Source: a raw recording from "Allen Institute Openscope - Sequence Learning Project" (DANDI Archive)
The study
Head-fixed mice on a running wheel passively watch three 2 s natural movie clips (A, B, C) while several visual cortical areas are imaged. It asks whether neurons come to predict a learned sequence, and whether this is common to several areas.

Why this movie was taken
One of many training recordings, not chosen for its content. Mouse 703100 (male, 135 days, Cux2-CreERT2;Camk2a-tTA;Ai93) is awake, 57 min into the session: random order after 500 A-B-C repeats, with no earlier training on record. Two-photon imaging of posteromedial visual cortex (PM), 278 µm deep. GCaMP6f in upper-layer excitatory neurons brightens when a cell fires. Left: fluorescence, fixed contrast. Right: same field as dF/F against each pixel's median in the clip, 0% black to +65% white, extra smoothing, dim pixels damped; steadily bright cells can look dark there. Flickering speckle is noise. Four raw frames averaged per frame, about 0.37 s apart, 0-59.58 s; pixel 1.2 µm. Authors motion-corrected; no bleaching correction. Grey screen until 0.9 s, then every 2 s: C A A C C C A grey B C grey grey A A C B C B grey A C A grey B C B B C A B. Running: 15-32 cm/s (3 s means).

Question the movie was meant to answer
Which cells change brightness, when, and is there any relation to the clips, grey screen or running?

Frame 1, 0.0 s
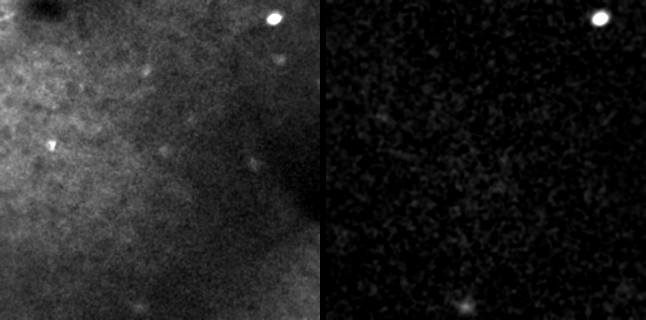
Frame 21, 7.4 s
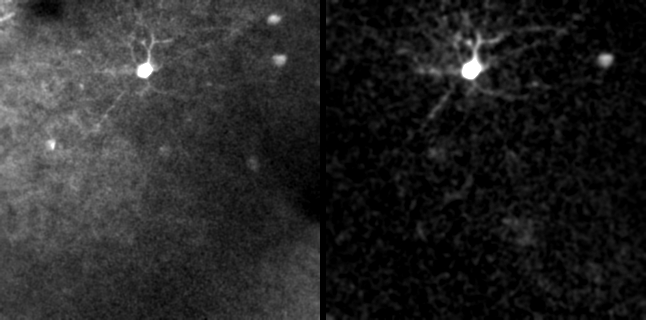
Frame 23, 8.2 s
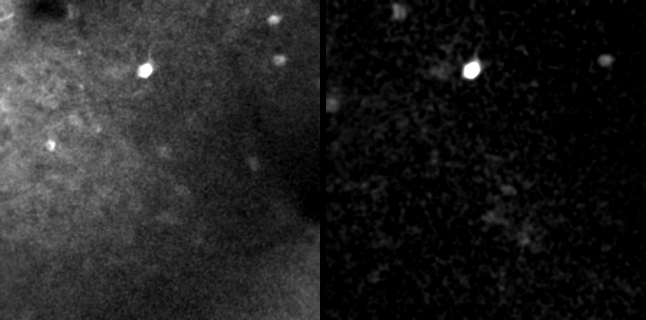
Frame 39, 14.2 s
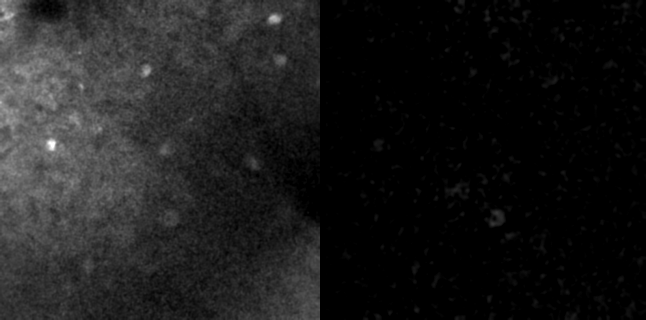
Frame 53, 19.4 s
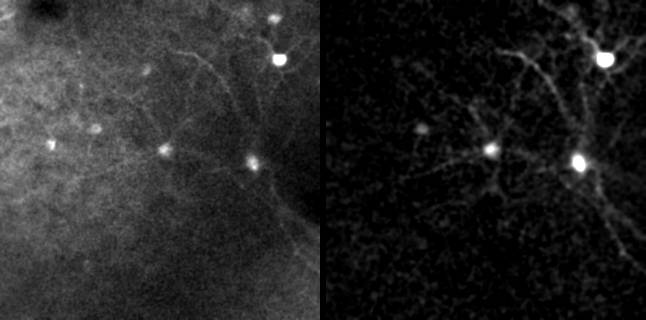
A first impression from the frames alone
A fixed set of beaded neurites lights once per grey period, 0.7-1.3 s after clip offset. Seen: the same beads are lit at 0.4-0.7, 21.6, 38.0-39.1 and 46.2-46.5 s, in four of five grey periods, and never start in a clip. Two separate rows light together. In the 4 s grey they fade by about 22.7 s and do not recur, which suggests a transient after offset rather than a sustained grey response. Latency is about 0.7 s after C, 1.1 s after B and 1.3 s after A, one case each. The first grey after A (14.9 s) failed, so the preceding clip alone does not decide it. Inference: one branching axon, or dendrites of an out-of-plane cell, carries an offset, omission or internally generated signal that no in-plane soma matches. The notes report it again a day later.

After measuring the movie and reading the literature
A nerve fibre that fires on blank screens
In one mouse watching film clips, a set of tiny beads that looks like one nerve fibre, found again in the same place the next day, fired strongly in six of seven blank-screen periods and only weakly, twice, in 53 clip presentations.

What cannot be settled comes first. Why this neurite fires in grey is untested: there is no pupil record, luminance-matched blank, untrained session or full session here. A fixed-delay offset response was tested and came out against.

What is seen is one set of tiny beads in the neuropil of one mouse, in a row beside a steadily bright soma and a cluster about 50 µm away. They rise and fall together (r = 0.92). In the main movie full events occur in four of five grey bouts and start in none of 25 clip presentations; outside the event windows the trace stays below 1.4 SD. Correcting for the best of 37 active spots leaves p = 0.005.

The same beads were found in the next day's recording (template correlation 0.60, displaced controls near zero). Both grey bouts are lit at about 20 SD. With a mask free of neighbouring somata, and permuting only the random-order block, p is 0.003-0.008. Two weak rises of about 5.5 SD occur in C clips, and displaced masks show that they are real. The summed count is six of seven grey bouts with a full event, and none of 53 clip presentations, with two weak exceptions. So the first reader's 'never in a clip' holds for the main movie only.

Latency after grey onset runs from 0.44 to 1.86 s, wider than claimed; after clip A it is 1.20, 1.24 and 1.86 s, with one failure. Four raw frames were averaged per frame, so onsets are blurred by about 0.37 s. That cannot create the beads or a spread above 1 s. Cropping, smoothing and median subtraction cannot create a bead pattern that recurs in unseen events and on another day. Choosing one-minute excerpts could, however, exaggerate the exclusivity.

Evidence against a private signal also exists. On day 2 other spots were strong in one grey bout or the other, so shared state is not excluded, and sharpness correlated at 0.31. Two somata in another mouse's PM prefer grey, with similar delays and failures (4 of 7 bouts each); two other movies had no such spot.

The simplest reading, inferred, is the axon of a blank-preferring excitatory neuron with unreliable timing (about 65%). An omission or internally generated signal has no specific support (about 10%). The nearest opened paper, PMC10849505, already reports grey-responsive V1 cells and temporal structure in grey that training barely changes. What remains new is narrow: one such axon-like neurite in PM, found again a day later. Applying the bead mask to every grey period of the full sessions, with pupil, would decide.

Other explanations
1. Fixed-latency offset response (about 8%). Against: 0.44-1.86 s; three after A differ and one A failed; the second day's 4 s grey event peaks about 2.4 s after offset.
2. Omission, prediction-error or internally generated signal (about 10%). For: long variable latency and near-silence in 26 s of fixed A-B-C (one weak rise). Against or neutral: grey in random order omits no particular clip, and plain blank preference predicts the same. Untested: pre-training session.
3. Arousal, pupil or movement at grey (about 15%). Running in 3 s bins does not correlate (0.01 and -0.17). On day 1 no other active spot exceeds r = 0.35 with grey. On day 2 several do: the soma near (136,206) and the spot near (86,263) are strong in the second grey bout, and the spots near (16,120) and (110,79) in the first. None is strong in both, but shared state in grey is not excluded.
4. Chance from scanning many neurites (about 2%). Corrected p = 0.005 on day 1; day 2 p = 0.003-0.008. The first reader's choice of this neurite was post hoc; day 2 is the nearest to an independent test, but he had also noted it.
5. Motion, focus, screen light or processing artefact (under 2%).
6. Dendrite or axon of an in-plane soma (under 5% for the somata seen). Day 1: best soma r = 0.19. Day 2: the adjacent soma is silent in the first event and rises about 1.7 s before the beads in the second (r = 0.45); the soma at (16,120) reaches r = 0.56 but misses the second event and fires in clips. An out-of-plane parent is untested.
7. Two co-active axons rather than one (about 20%): rows are not joined in this plane.

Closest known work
NEAREST: PMC10849505 (opened, passages read). Same: passive sequence viewing, mouse layer 2/3 calcium imaging, grey-responsive cells (number about unchanged by training), a subpopulation active about 300 ms after grey onset and another ramping late in the 800 ms grey, present before training. Only one of 107 B-responsive cells fired exclusively in an omission. Different: V1 somata, gratings, regular grey, cells not tracked across days. Left as new: one blank-preferring axon-like neurite in PM, re-found the next day, with variable 0.4-1.9 s latency.
PMC11787536 (opened, passages read): images replaced by grey on 5% of presentations; excitatory neurons overall did not respond to omissions except at middle depth in LM, VIP cells did. Different: trained task, V1 and LM populations, no axons.
PMC10963032 (abstract only): chandelier cells respond to arousing events and mismatch; inhibitory, V1.
PMC10328511 (abstract only): locus coeruleus axons carry visuomotor prediction error; a different axon type.
PMC8918919 (abstract only): LPN axons in V1, orientation, direction and spatial frequency selectivity.

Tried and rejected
Latency ordered by preceding clip: one case per clip on day 1, and A alone spans 1.20-1.86 s over both days. Wider extent of the axon: of the remote or extension sites probed, only (40,258) exceeds 4 SD, in one event; the others never do. Day-2 mask drawn from day-2 events took in a soma and gave a false rise at 39-40 s and an inflated permutation result; replaced by the day-1 bead mask. In-plane parent soma: none matches both days. Grey preference as general in this dataset: not so, 0 of 39 spots in two movies. rec_16014772 was not opened: it has no grey periods and another mouse and area, so it could not test this.

